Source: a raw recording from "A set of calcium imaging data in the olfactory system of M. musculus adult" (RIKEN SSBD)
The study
In vivo two-photon GCaMP imaging at several levels of the adult mouse olfactory system, comparing activity during nasal airflow (natural breathing, artificial sniffing or continuous flow) and during odors at several dilutions.

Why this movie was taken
It is one trial of a concentration series (other trials used guaiacol or acetophenone) in a tracheotomized mouse given artificial sniffing, one cycle per 0.6 s (inferred). It is a blank trial without odor, inferred from the file name. Mitral/tufted cells of the olfactory bulb carry GCaMP3, brighter when calcium rises; that these are dendrites in glomeruli is inferred. Both panels show the same 497 x 24 µm strip, 0.66 µm per pixel, enlarged 3x. Top: fluorescence in gray, fixed contrast, lightly smoothed. Bottom: dF/F against the mean of 48-53 s, blurred 4 µm: black no change, red +30%, yellow +80%, white +150% or more, blue -25%, cyan -50%. 208 frames, 0.106 s apart, each the mean of 3 scans, cover 48.0-69.8 s of a 73 s recording. Stimulus times are not recorded; odor onset in the odor trials is inferred at about 55 s. Motion and bleaching are uncorrected, detector offset is not subtracted, and no breathing trace is available.

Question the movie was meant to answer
Does fluorescence in the strip change over time during artificial sniffing without odor, and if so when and where?

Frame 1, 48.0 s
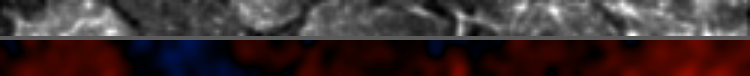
Mitral and tufted cells, the output neurons of the olfactory bulb, carry GCaMP3 here, and the strip probably crosses their apical dendritic tufts in several neighbouring glomeruli. Rounded patches of fine, bright processes fit that reading; the dark gaps between them may hold unlabelled periglomerular cells or blood vessels. In each glomerulus, axons of sensory neurons sharing one odorant receptor release glutamate onto these tufts, while local interneurons restrain both sides of the synapse. Other work shows that many sensory neurons also respond to the mechanical force of airflow, so sniffing can drive glomeruli without odor. Tracheotomy separates nasal airflow from the animal's breathing, and this presumed blank trial asks what the artificial sniffs, about one every 0.6 s, evoke on their own.

At this moment calcium is near baseline but uneven: the glomerulus-like territory near one end and the tissue at the opposite end sit modestly above their 48-53 s mean, while a dim territory beside the first sits slightly below. Glomeruli may be at different phases of the sniff-driven cycle, or differ in how strongly airflow drives them. A single frame cannot separate this from noise, slight tissue movement or bleaching; repetition at the sniff interval would support airflow drive.

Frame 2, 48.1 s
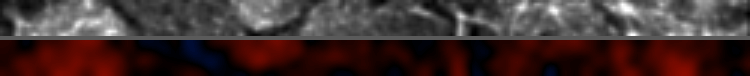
The tufts stay within about 10% of resting calcium, and no glomerulus gives a response beyond that over this single 0.1 s step. The territory near one end and the small rounded glomerulus beyond the dim neighbour rise together, each from about 5% to about 10% above its mean, while the dim neighbour drifts back to baseline. The tissue at the extreme opposite end loses most of its small elevation.

Glomeruli following the sniffs a little out of step could diverge like this, the near-end and rounded ones still filling with calcium while the far end is already emptying. The far-end fall is only a few percent of resting fluorescence. In other work GCaMP3 signals decay in roughly 0.2 s in beating heart cells [PMC4630588], so 0.6 s sniffs should be smoothed but not erased, and a fall this small need not be an artefact. Photon noise is still a fair alternative, because two frames cannot establish a rhythm.

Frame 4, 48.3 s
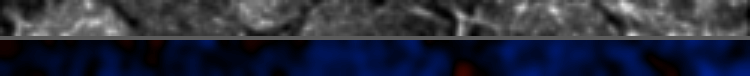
Calcium in the tufts appears to fall together across nearly all the glomeruli, as a shared airflow drive would predict between sniffs. Territories modestly above their mean at 48.1 s pass through near-baseline values and lie slightly below it 0.2 s later. The tissue between the small rounded glomerulus and the far end dips first, while that glomerulus and the one at the near end lag by about a frame, perhaps only because they started higher. The base of the branched bright process stays slightly elevated.

Glomeruli at opposing phases now look less likely than glomeruli slightly offset within one shared cycle, and the near-end elevation did not persist. Between sniffs, sensory input would drop and the tufts would pump out and buffer their calcium. The fall, roughly 10% of resting fluorescence over 0.2 s, is brisk but within reach of GCaMP3 if much of the resting signal reflects ongoing activity. A small shift in depth, from pulse or breathing, remains another way to dim everything at once. A synchronous rebound near 48.7 s, repeating every 0.6 s, would favour sniff drive.

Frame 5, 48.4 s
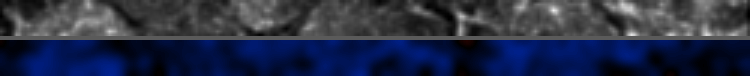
Tuft calcium reads below its mean across most glomeruli for a second frame, so the dip is more than single-frame flicker. The near-end glomerulus, which had lagged, now falls clearly, to about 8% below its mean, and is among the lowest. The small rounded glomerulus also dips, and the base of the branched process loses its elevation. The far-end tissue, by contrast, stops falling and is edging back toward baseline.

A shared lull between sniffs remains plausible: with less glutamate released by sensory axons, the tufts would extrude and buffer calcium, and glomeruli starting higher would reach their low point later. Differing airflow sensitivity or local inhibition could also stagger them. Within the near-end glomerulus, fine processes seem to dim unequally, but no more than they differ between frames of equal calcium, so this is probably noise and not a change of depth. The far end's early turn makes a uniform shift in depth less sufficient, though tilt could still explain it.

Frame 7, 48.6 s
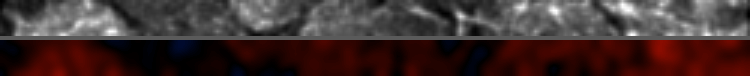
Calcium rebounds in the tufts of most glomeruli, as expected if a new artificial sniff makes sensory axons release glutamate again. The far-end tissue leads, crossing above its mean at 48.5 s while most of the strip is still near or below baseline; the near-end glomerulus and the central territories follow about 0.1 s later. The dim neighbour stays near baseline, perhaps because its receptor type is less sensitive to airflow or because it is weakly labelled.

The high-low pattern of 48.0 s, strong at both ends and weak in that neighbour, thus returns after about 0.6 s, which favours sniff entrainment. Because the far end also fell early, its turn at 48.4 s now looks less like noise than a small phase lead, possibly from faster sensory drive.

The base of the branched process has already risen by 48.5 s and then changes little, but it is too small for one cycle to show whether it follows the rhythm. One cycle is not a rhythm, and depth movement paced by airflow or breathing could repeat similarly.

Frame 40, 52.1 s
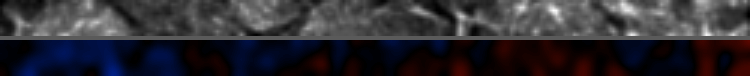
The tufts still cycle around the same resting calcium level three and a half seconds on, swinging by about 7-8% either way once per 0.6 s. The near-end glomerulus is lower now only because this moment falls just after a trough, whereas 48.6 s was near a peak. In the latest cycle, most glomeruli rise at 51.6 s, peak around 51.7 s and bottom out near 52.0 s, in phase with the earlier peak.

The order also recurs. The far-end tissue runs a few tens of milliseconds ahead of the central territories, falling below its mean by 51.8 s, while the near-end and small rounded glomeruli trail them by about 50 ms. The dim neighbour swings only about a third as far, roughly 0.1 s behind the central territories. Glomeruli differing in airflow drive or inhibition would give such repeatable offsets, so noise is now unlikely.

The swings dim and brighten each glomerulus in proportion to its own fluorescence, with hardly any sideways motion, as a calcium rhythm should. In other work calcium signals in tufted cells, and in fewer mitral cells, also lock to the sniff without odor [PMC7378796]. Some depth movement could still add to them.

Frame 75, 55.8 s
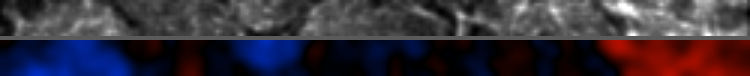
The glomeruli no longer cycle around one shared resting level. The cycle stays regular until about 55 s, though its level sags by a few percent nearly everywhere after 53.6 s. Then, after a shared peak at 55.3 s and a fall by 55.5 s, the near-end and small rounded glomeruli keep sinking, to about -14% and -18% at 55.7 s, with the rounded one well below any earlier trough. Calcium in the far-end tufts reverses by 55.7 s and averages about +13% at 55.8 s, against +9% at its best before. The central territories return only to baseline.

This split comes near the inferred odor onset, and in other trials of this series odor responses begin at about 55.1-55.3 s, so a valve may have switched here even in a blank. The near-end and rounded glomeruli also fall with guaiacol 1:8100 or acetophenone 1:2700, which suggests reduced sensory drive or recruited inhibition that does not depend on one odor. The far-end tufts do the opposite there and are suppressed, so this blank does not look like a simple trace of those two odors. The decreases follow glomerular outlines and spare the dim neighbour, as glomerulus-specific input predicts and tilt does not. One cycle cannot settle it; persistence over the next sniffs would favour a neural response.

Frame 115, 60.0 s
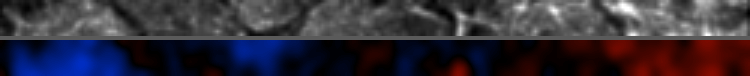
Tufts in the near-end and small rounded glomeruli are held at a lower calcium level, about 13% below their earlier mean, while still following every sniff. Their peaks reach only about -4 to -11% and their troughs -17 to -20%, with swings somewhat smaller than before. The central territories sink too, by about 4%, while the dim neighbour between the two suppressed glomeruli does not. This strengthens the case for reduced tonic drive or sustained interneuron inhibition, perhaps after an airflow change at a valve switch.

The far-end tufts do the opposite, and only for a while. Their level stays raised for the next few sniffs, peaking near +16% at 56.4 s with troughs close to baseline, and then subsides: the peaks fall to about +9% and the troughs to about -7% by 59.7-60.0 s. Sensory adaptation or growing inhibition could end their excitation while the suppression elsewhere holds.

Uniform bleaching cannot explain this divergence. The tissue stays in register and each glomerulus keeps its pattern of processes, which makes a lasting depth shift unlikely.

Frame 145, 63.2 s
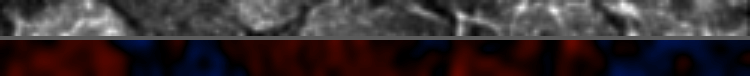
Calcium in the near-end and small rounded glomeruli returns to cycling around its original level, so their suppression was temporary. It holds through a trough of about -18% at 61.0 s and then lifts over two or three sniffs: successive near-end peaks run from -8% at 60.6 s to -1% at 61.3 s and +8% at 61.9 s. The central territories recover with them and now peak at about +8 to +10%, slightly higher than before the suppression. The far-end tufts peak at about +9% until 61.8 s, then weaken to about +4% by 63.0 s, and are below baseline again by 63.2 s, still falling ahead of the others. The dim neighbour remains nearly flat.

Responses in the odor trials of this series end at the same time, about 61.5 s, so a gated stimulus of roughly 6 s probably reached the nose here too, such as valve air that altered flow, or an odor carried in the line. When it ended, sensory drive to the suppressed tufts would return or inhibition of them would lift. Bleaching would not reverse, and slow tissue drift would not be expected to keep the odor trials' timetable.

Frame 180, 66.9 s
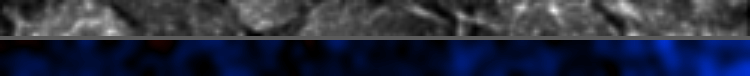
The tufts keep following the artificial sniffs, and the near-end and small rounded glomeruli hold their recovery. The low calcium at 66.9 s is part of one trough: a similar dip occurred at 66.3 s, with a peak near 66.6 s between them. At 66.4 s the far-end and central tissue is already recovering while the small rounded glomerulus is at its lowest. This phase order has outlasted the temporary suppression, so it probably reflects stable differences in airflow drive or local circuitry.

What has changed is the balance between glomeruli. The central territories, mildly suppressed earlier, now overshoot: their peaks reach about +12% at 66.0 s, against +4 to +8% in most early sniffs, and their troughs are shallower. The far-end tufts, excited earlier, drift the other way, with peaks near baseline and troughs of about -12%. Glomeruli may thus swing past rest in the direction opposite to their response. Sensory adaptation or lingering inhibition could lower the far end, and rebound from inhibition could raise the centre. In trials of this series in which odor strongly excites glomeruli, many also fall below their starting level afterwards. Strip-wide bleaching cannot move two territories in opposite directions, though local drift could contribute.

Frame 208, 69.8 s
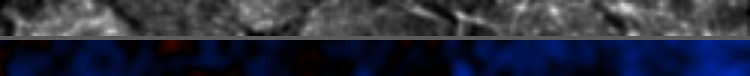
The tufts are still following the artificial sniffs at the end of the movie, and nothing suggests that the temporary suppression has returned. In this last cycle most glomeruli bottom out at 69.3-69.4 s, peak at 69.6-69.7 s and are falling again by 69.8 s. The far-end and central tufts recover by 69.5 s, while the near-end and small rounded glomeruli are still low. The far end regains a little, peaking at about +4% at 68.3 and 69.0 s after staying below its mean around 67.8 s, but it is back near baseline in the last sniff. The central overshoot is fading. Both would fit an after-effect wearing off, with a little bleaching or drift on top.

The near-end glomerulus drops from about +2% to -6% between 69.2 and 69.3 s. That is no faster than the same glomerulus falls when an odor response ends in other trials, so GCaMP3 can follow it. In those trials the sniff-rate swing also shrinks sharply in some glomeruli while others keep theirs, which shared tissue movement would not do. The rhythm is therefore probably mostly neural, although without breathing or stimulus records the drive behind it and behind the slower change is unproven.

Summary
Olfactory sensory neurons probably excite mitral/tufted dendrites in glomeruli with each artificial sniff, while interneurons limit both transmitter release and dendritic firing. GCaMP3 reports the resulting tuft calcium, which rose and fell by about 7-8% every 0.60 s from 48.0 to 69.8 s. The far end led the central territories by about 30 ms, the near-end and small rounded glomeruli trailed by about 50 ms, and the dim neighbour swung only a third as far.

Near 55.5 s, when the odor trials of this series also begin to respond, the glomeruli diverged. The near-end and small rounded glomeruli sank to about 13% below their earlier mean and stayed there, still rippling with each sniff, and the central territories fell by about 4%. The far-end tufts rose, peaking near +16% at 56.4 s, then subsided to +9% peaks by 60 s. Recovery came over two or three sniffs from about 61.2 s. Afterwards the central territories briefly overshot and the far end slipped below its original level.

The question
Yes: fluorescence changes in two ways. Most glomeruli cycle every 0.6 s throughout. The tissue hardly moves sideways (under 0.1 µm at the sniff rate), the swings scale with each glomerulus's brightness, and odor trials abolish most of the swing in some glomeruli while others keep it. Calcium is therefore a better explanation than movement, though a small movement part cannot be excluded.

A slower change lasts from about 55.5 to 61.5 s: near-end and small rounded glomeruli down, centre slightly down, far end up and then declining. It keeps the timetable of the odor trials, so the animal probably received a gated stimulus. Without stimulus or breathing records, that stimulus cannot be named, nor can odor be excluded.

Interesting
1. The blank resembles an odor trial in some glomeruli and reverses it in others. The near-end and small rounded glomeruli fall by about 12% with guaiacol 1:8100 and 24% with acetophenone 1:2700, as they do here by 13%. The far end, raised here, is suppressed by both odors, and the centre, lowered here, is excited by both. Valve air, altered flow or a different contaminant fits better than a trace of either odor. I am confident of the pattern, not the cause. Log valves and airflow, measure odor with a photoionization detector, and repeat blanks.

2. The near-end and small rounded glomeruli stay suppressed whether the far end is excited, as here, or itself suppressed, as in those odor trials. Far-end activity is thus not needed to inhibit them. Lateral inhibition from unseen glomeruli is possible, but in other work strong lateral inhibition is sparse [PMC6367436], and reduced sensory drive would do as well. My confidence is moderate. Image sensory axon calcium in the same glomeruli, then block inhibition locally.

3. After-effects run opposite to the response: the excited far end later falls about 4-5% below its mean, and the mildly suppressed centre overshoots. In odor trials many strongly excited glomeruli also end below rest. Adaptation and rebound are likely, but bleaching or drift could add to the far-end fall. My confidence is low to moderate. Vary stimulus length and include a calcium-insensitive marker.

